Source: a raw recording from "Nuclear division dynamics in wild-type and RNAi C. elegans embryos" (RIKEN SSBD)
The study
A collection of 3D time-lapse DIC recordings of early C. elegans embryos, either wild type or with one gene silenced by RNAi, made to measure nuclear division dynamics.

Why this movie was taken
It is one recording of many, and was not chosen for what it shows, so it may be uneventful. It films one embryo after RNAi of gei-4 (W07B3.2); the record lists another gei-4 RNAi recording and several wild-type (N2) ones. Imaging is label-free DIC: there is no fluorescent marker, and grey levels reflect optical contrast, not the amount of any molecule. The six panels are six focal planes of the same embryo, 3.5 µm apart, in reading order (left to right, top row then bottom), so a nucleus can pass from one panel to the next. Stated scale 0.158 µm per pixel. Anterior is not marked. There are 180 frames, 40 s apart, from 0 to 119.3 min; time zero is the start of recording, and time since fertilisation is not recorded. Each frame was shrunk and divided by its median brightness, so overall brightness changes over time cannot be interpreted. Sixteen frames are missing from this copy and are black. How strongly the gene was silenced is not stated.

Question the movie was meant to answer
When, where and in what order do nuclei divide in an early embryo after gei-4 RNAi, and does this differ from wild type?

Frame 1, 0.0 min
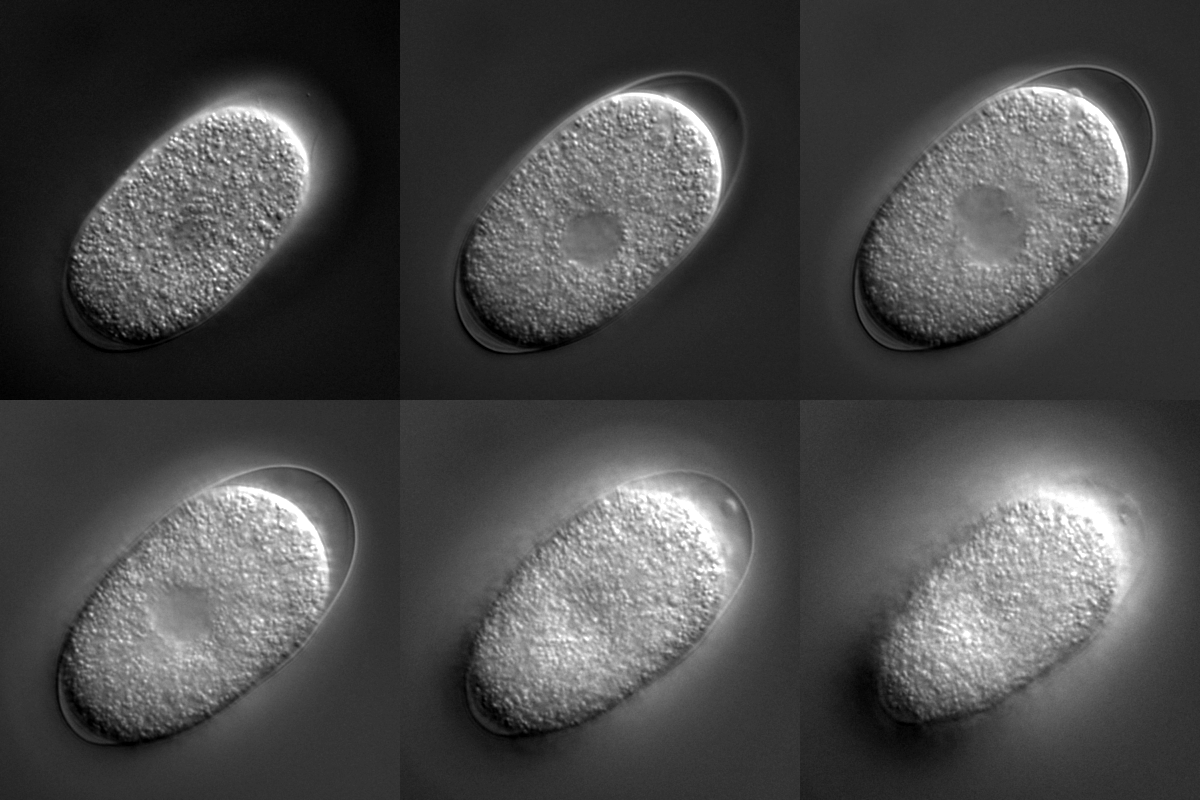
This is a fertilised *C. elegans* egg, a single cell packed with yolk granules inside its eggshell. Normally the egg and sperm pronuclei meet, move to the centre with the sperm-derived centrosomes and rotate onto the long axis. The envelopes then break down, and cortical forces pull the spindle toward the posterior. Division gives a larger anterior AB and a smaller posterior P1, with AB dividing first. In DIC, nuclei appear as smooth areas because they exclude granules.

The gei-4 product was identified in other work as a partner of GEX-3, a regulator of the actin cytoskeleton. The recording asks whether reducing it changes when, where or in what order nuclei divide.

The embryo is still undivided, with no cleavage furrow. A smooth zone 7–10 µm across lies near its centre over about three focal planes. In the third plane it is larger and slightly two-lobed, so the pronuclei have probably met and centred, lying obliquely to one another, shortly before or around envelope breakdown. A single still frame cannot exclude a single large nucleus. A small body in the wide gap beneath the shell at one end is possibly a polar body, which would suggest, but not establish, that this end is anterior. Nothing here is yet clearly abnormal.

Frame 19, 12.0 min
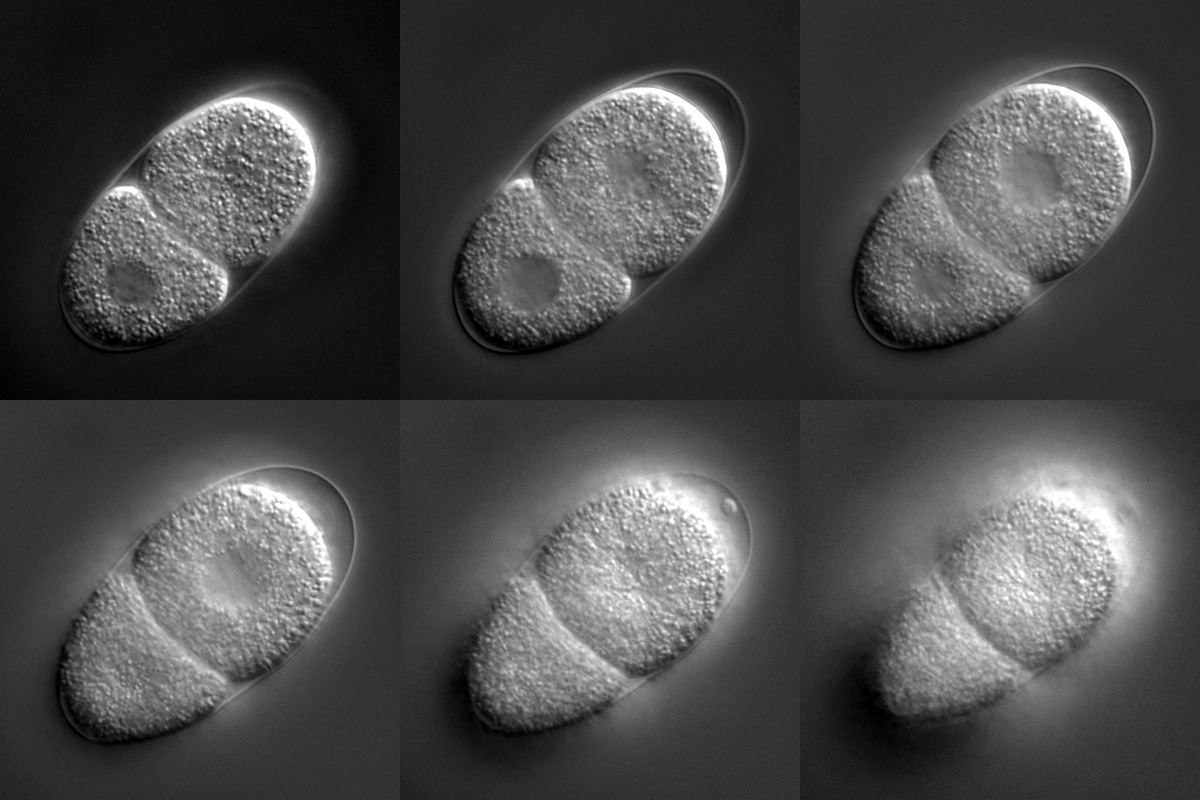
The embryo has completed its first mitosis and cytokinesis, making two unequal cells, each now in interphase. The clear nuclear outline was lost by 2 min, supporting the earlier reading that envelope breakdown was near. An actomyosin ring, probably positioned by the anaphase spindle and its asters, indented the cortex by 4 min and separated the cells in most planes by about 6 min. The larger daughter lies at the end with the possible polar body, so it is most likely AB, and the smaller one P1. Normally this inequality comes from stronger posterior pulling on the spindle.

Nuclei reformed by about 8 min and enlarged through 12 min, probably by importing protein and decondensing chromatin. The AB nucleus moved from near the new boundary to its cell's centre, while P1's came to lie in shallower planes. AB has also rounded, bulging into P1. Both nuclei remain intact, so division order is still open; nothing here clearly departs from wild type.

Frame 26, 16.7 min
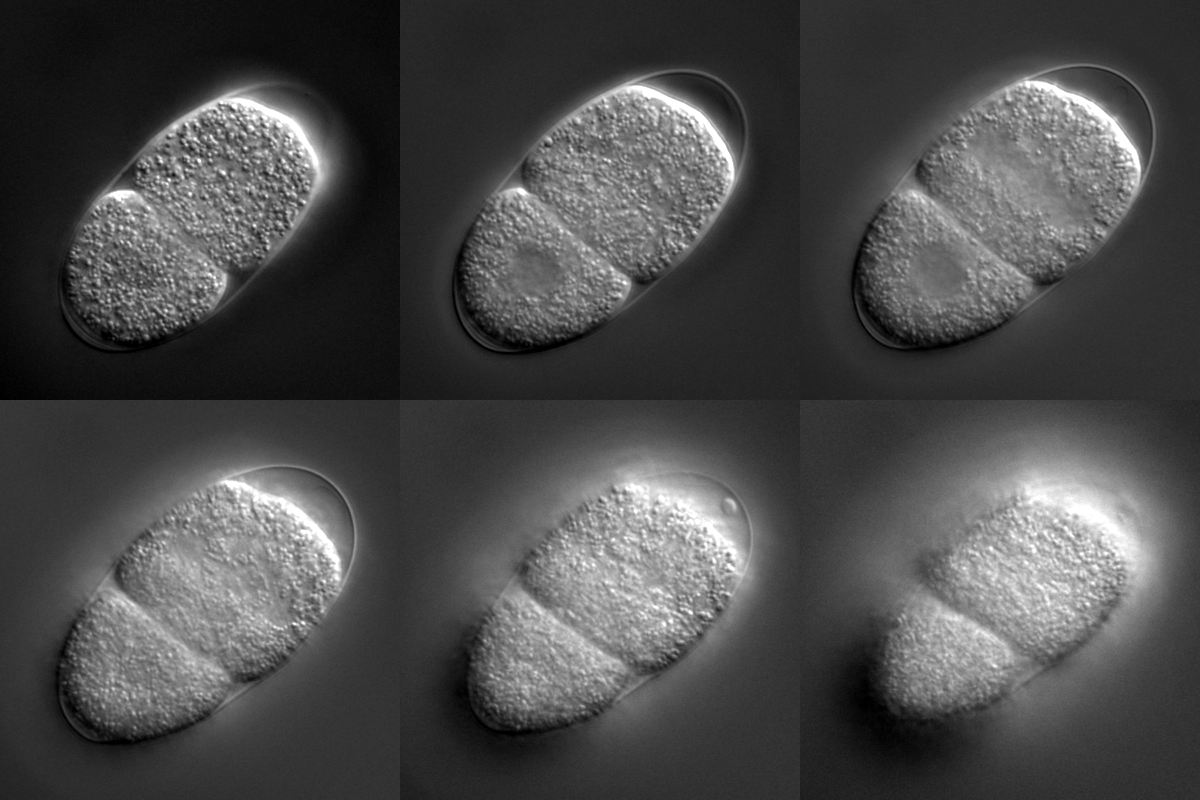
AB has entered mitosis ahead of P1, the order normally seen in wild type. Its nuclear outline was clear until about 15.3 min, indistinct at 16.0 min and gone by 16.7 min, so its envelope has probably broken down. In its place, a granule-poor band runs across AB, roughly perpendicular to the embryo's long axis. This is probably the transverse spindle with its asters, whose microtubules help exclude yolk granules; chromosomes are not resolved, so metaphase and early anaphase cannot be separated.

AB also changed shape abruptly after 16.0 min, widening across the egg while its free anterior surface and its boundary with P1 flattened. Spindle elongation and cortical forces may contribute, but no furrow is visible.

P1 still has an intact nucleus, which has moved about one plane deeper, closer to the cell's middle. Its delay fits P1's normally slower mitotic entry, linked elsewhere to less PLK-1 and CDC-25 and stronger checkpoint activity. No departure from wild type is evident.

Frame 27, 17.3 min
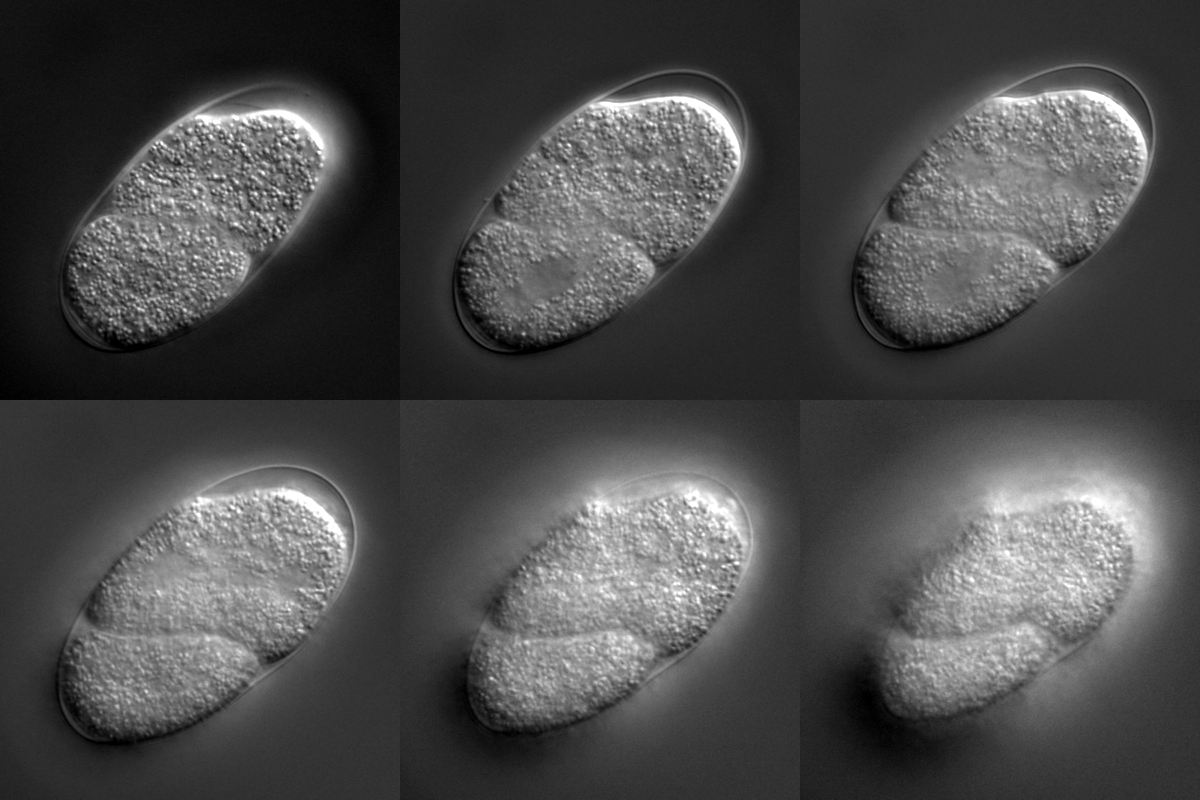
AB is probably in anaphase, its spindle swinging from transverse to oblique as it lengthens. The granule-poor band that ran across the embryo now lies roughly 40° off that direction, and the AB–P1 boundary has tilted with it within 40 s. One side of AB has pushed posteriorly beside P1 while P1's opposite side extends forward, so both cells are sheared. In wild type, the elongating spindle skews like this inside the confining shell, putting ABa anterior and ABp dorsal; the posteriorly advancing side is therefore probably the future ABp.

AB's free surface has also acquired a shallow dent, about midway along the oblique band. This may be the start of the cytokinetic furrow, but shape change alone could produce it.

P1's nuclear area has become elongated toward the embryo's long axis, with a softer edge. P1 may be nearing envelope breakdown, with its centrosomes aligned on that axis, though deformation by AB could contribute. AB still leads.

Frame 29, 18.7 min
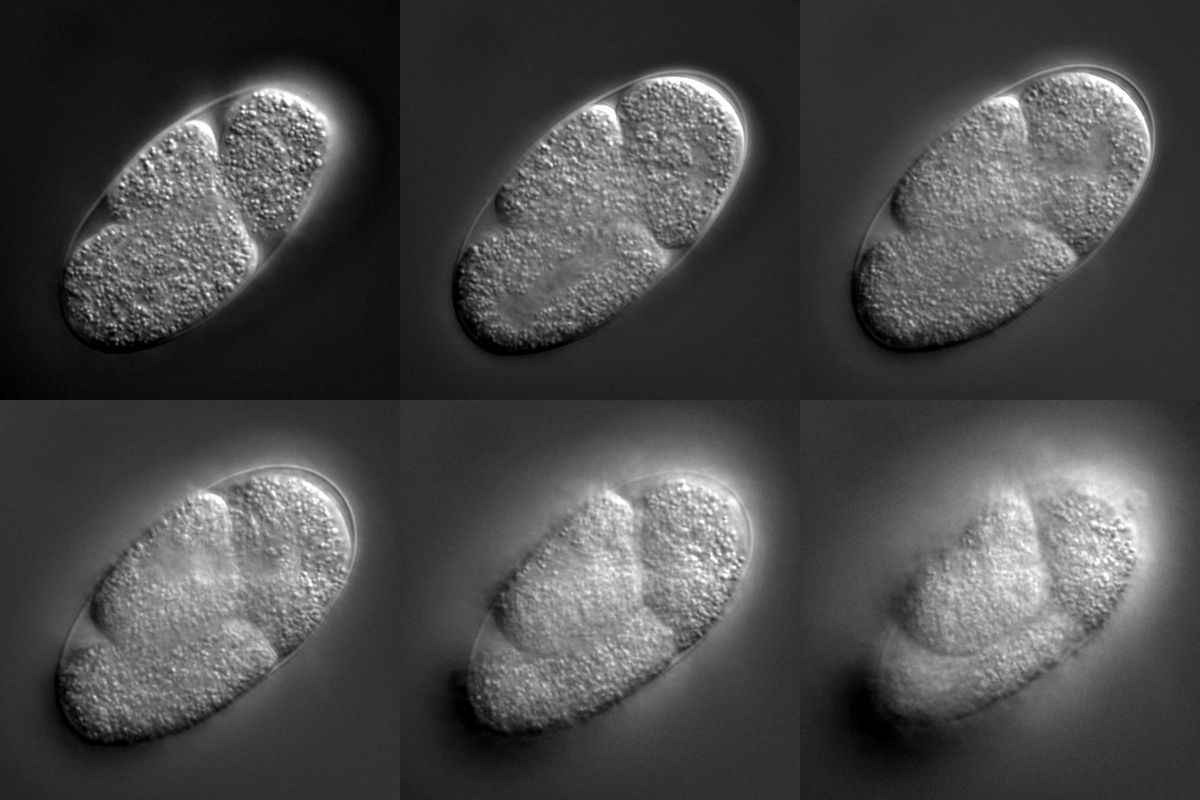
AB is dividing into ABa and ABp while P1 enters mitosis. The dent on AB's free surface deepened within 40 s into a sharp cleft at the same site, so it was the start of the furrow. By 18.7 min a boundary reaches P1 in the shallowest and deepest planes but fades in the middle ones, where the spindle midzone may still link the daughters; complete separation is not established. An actomyosin ring probably drives this ingression.

The daughters are already skewed: ABa pushes into the anterior gap, while probable ABp slides posteriorly over P1, which reaches forward along the opposite, presumably ventral, side. This begins the wild-type rhomboid arrangement.

P1's nuclear outline was gone by about 18.0–18.7 min, roughly 2 min after AB's. Its granule-poor zone has stretched into a band along the long axis, probably a spindle with its asters. AB's lead and the perpendicular spindle axes both match wild type.

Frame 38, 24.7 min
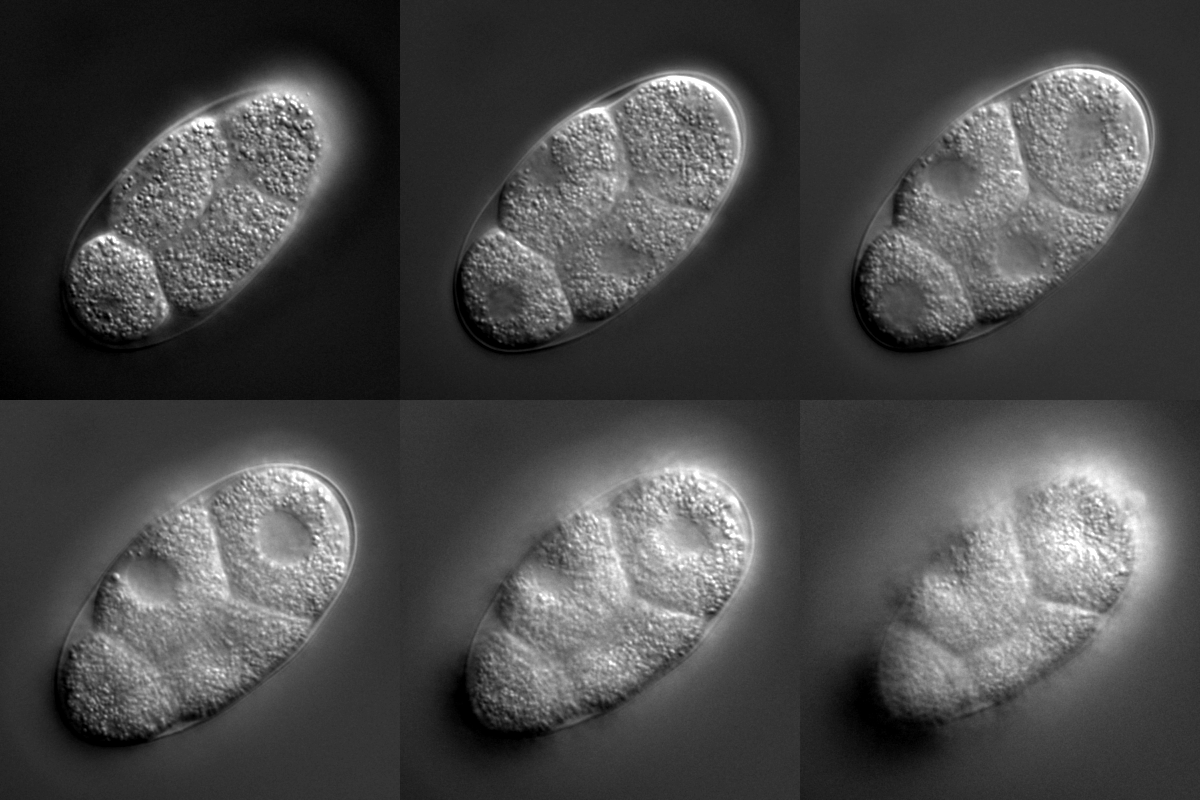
The embryo has reached the four-cell stage, and all four cells are in interphase. P1's furrow is evident by 20.0 min, cutting off a small posterior P2 from the larger EMS, again probably because cortical forces displaced the spindle posteriorly. This unequal cleavage strengthens the anterior–posterior assignment.

Smooth nuclei are reforming in the AB daughters and P2 by 20.7 min. They enlarge and sharpen by 24.0–24.7 min, as does EMS's, probably through protein import and chromatin decondensation. ABa's nucleus moves about one plane deeper. The ABa and ABp nuclei look largest, consistent with their head start; no cell shows envelope breakdown.

The cells settle into the wild-type rhomboid, with ABp and EMS between ABa and P2, their contacts flattening. P2 touches ABp and EMS but not ABa; in other work, these contacts carry Notch and Wnt signals, respectively, that specify fate. Cleavage order and geometry still appear wild type despite the gei-4 RNAi.

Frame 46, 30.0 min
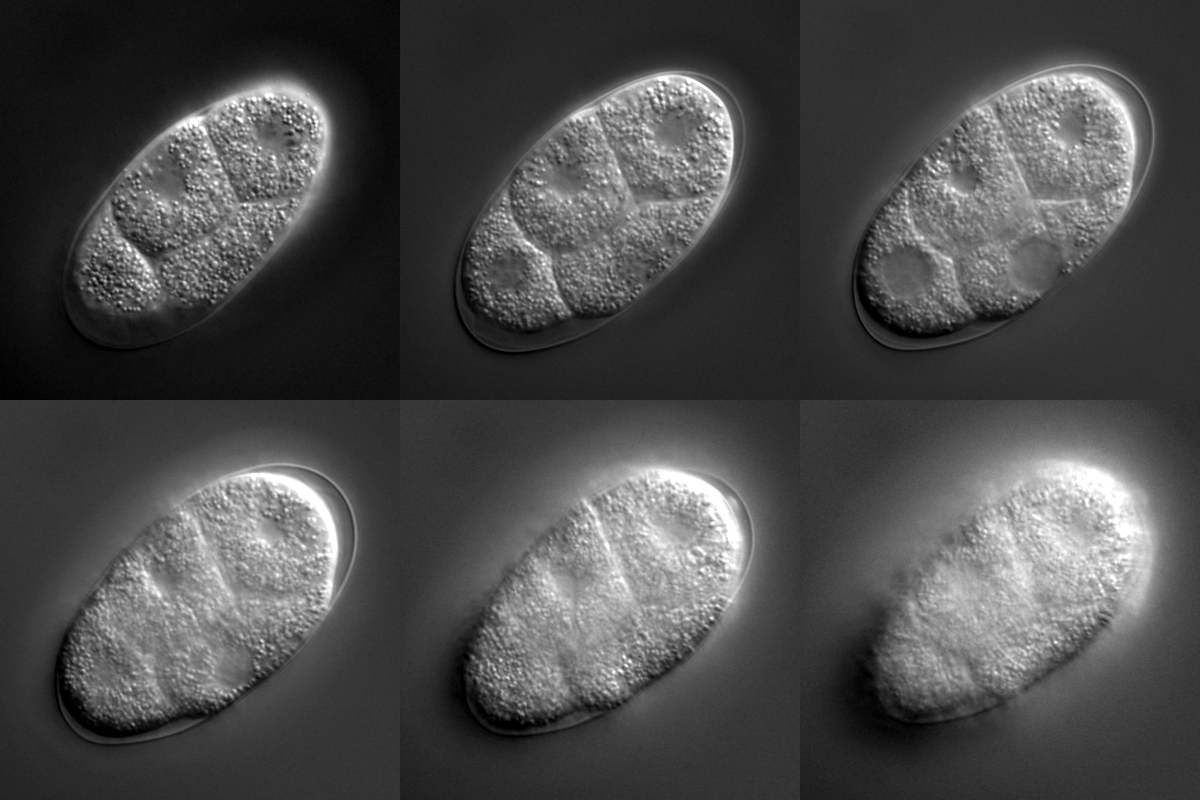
ABa and ABp have entered mitosis together, ahead of EMS and P2. Their nuclei were still clear at 28.0 min but had lost their outlines by 29.3 min, so envelope breakdown probably falls between. By 30.0 min each AB daughter has broad granule-poor areas in shallow planes, narrowing to a small area in the middle. ABa's widens again in the fifth plane; ABp's deeper end is less distinct. These are probably asters at opposite ends of spindles running through the depth of the embryo. That would be the left–right axis and fits wild type, though chromosomes are unresolved and no furrow is visible.

EMS and P2 keep large, intact nuclei, EMS's now near the ventral surface. The shared AB timing and the lag in P1's descendants fit lineage-specific cell-cycle control.

The cells have also packed together: P2 flattens against ABp and EMS, and gaps open beneath the shell at both ends. Tighter adhesion and cortical tension probably contribute, as may AB daughters lengthening in depth.

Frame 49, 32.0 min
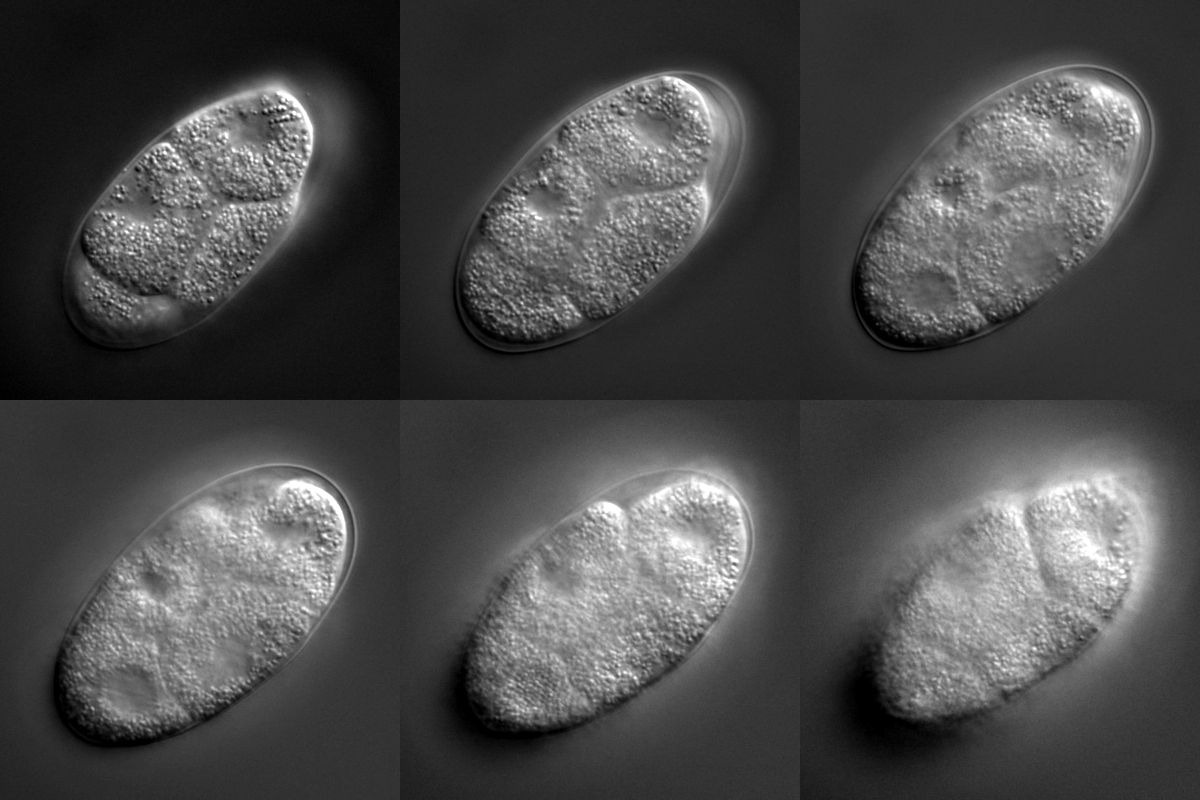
ABa and ABp are probably in anaphase and early cytokinesis, dividing through the embryo's depth, and both skew the same way. In the shallow planes ABa draws back from the anterior shell while ABp slides posteriorly over P2. In the deeper planes ABa instead advances into the anterior gap. A recess opens beneath the dorsal shell in the fourth plane and a rounded ABp lobe appears in the fifth, which suggests furrowing, but a furrow lying nearly parallel to the focal planes cannot be traced or called complete.

In wild type, this skew places left daughters ahead of right ones and sets the body's handedness; other work attributes it to chiral actomyosin flow. With anterior and dorsal as assigned, the deep side would be the left, so the direction matches wild type, provided the images are not mirrored and planes run away from the viewer. This actin-dependent step therefore appears intact despite gei-4 RNAi.

P2's nucleus, still intact, shifts about one plane deeper, probably pushed by ABp. EMS's outline softens, so it may be nearing envelope breakdown.

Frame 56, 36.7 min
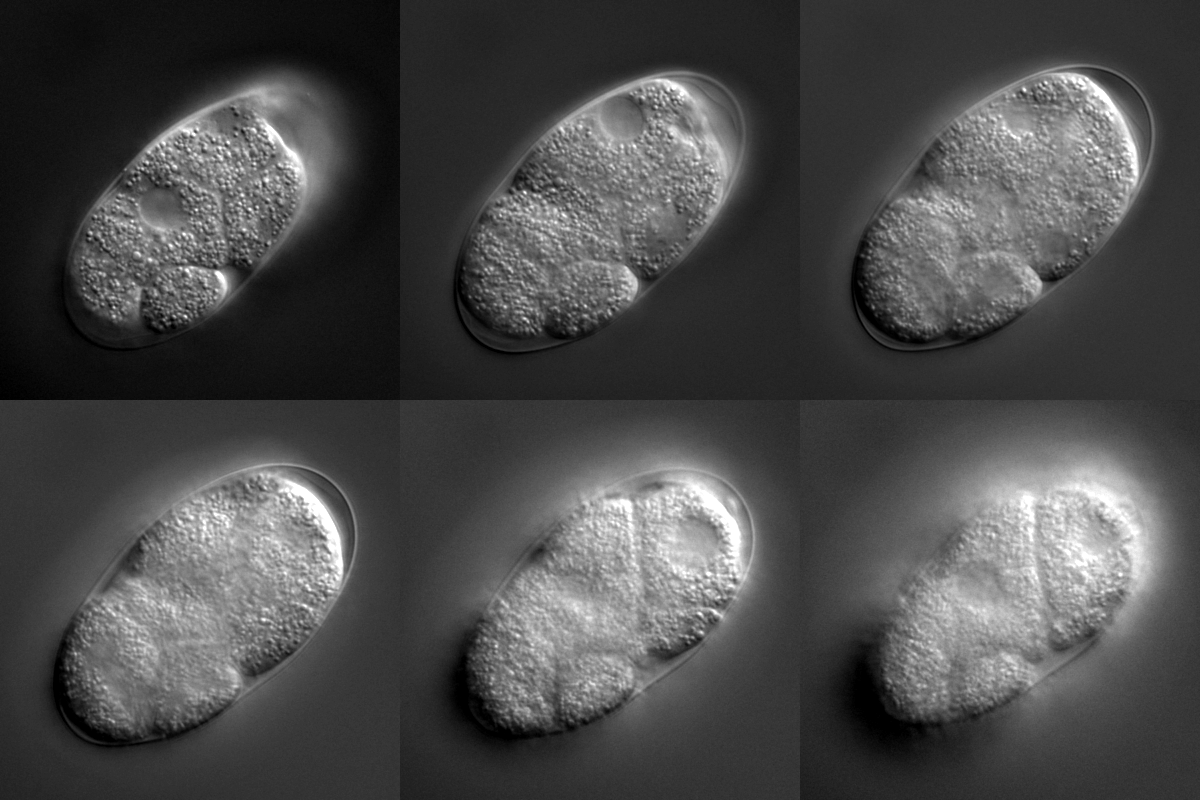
The embryo has gone from four cells to seven: both AB daughters have completed mitosis and EMS has divided behind them. By 34.7 min, smooth nuclei have reformed at opposite depths, and by 36.7 min ABar and ABpr lie shallow, ABal and ABpl deep. The deep nuclei lie farther anterior, supporting the earlier reading of left-ahead skew and complete division.

EMS shows no furrow at 33.3 min, but by 34.7 min a ventral notch separates anterior MS from smaller, rounded E. The notch is visible from shallow to deep planes by 36.7 min. Smooth areas in both cells suggest nuclei are reforming. In other work, Wnt and Src signals from P2 orient this spindle along the anterior–posterior axis and specify E as gut precursor; the axis fits, but fate is not visible.

P2 remains undivided. Its nucleus is distinct at 34.7 min but only a diffuse clear area by 36.7 min, so envelope breakdown is probable. The order AB daughters, EMS, then P2 still matches wild type.

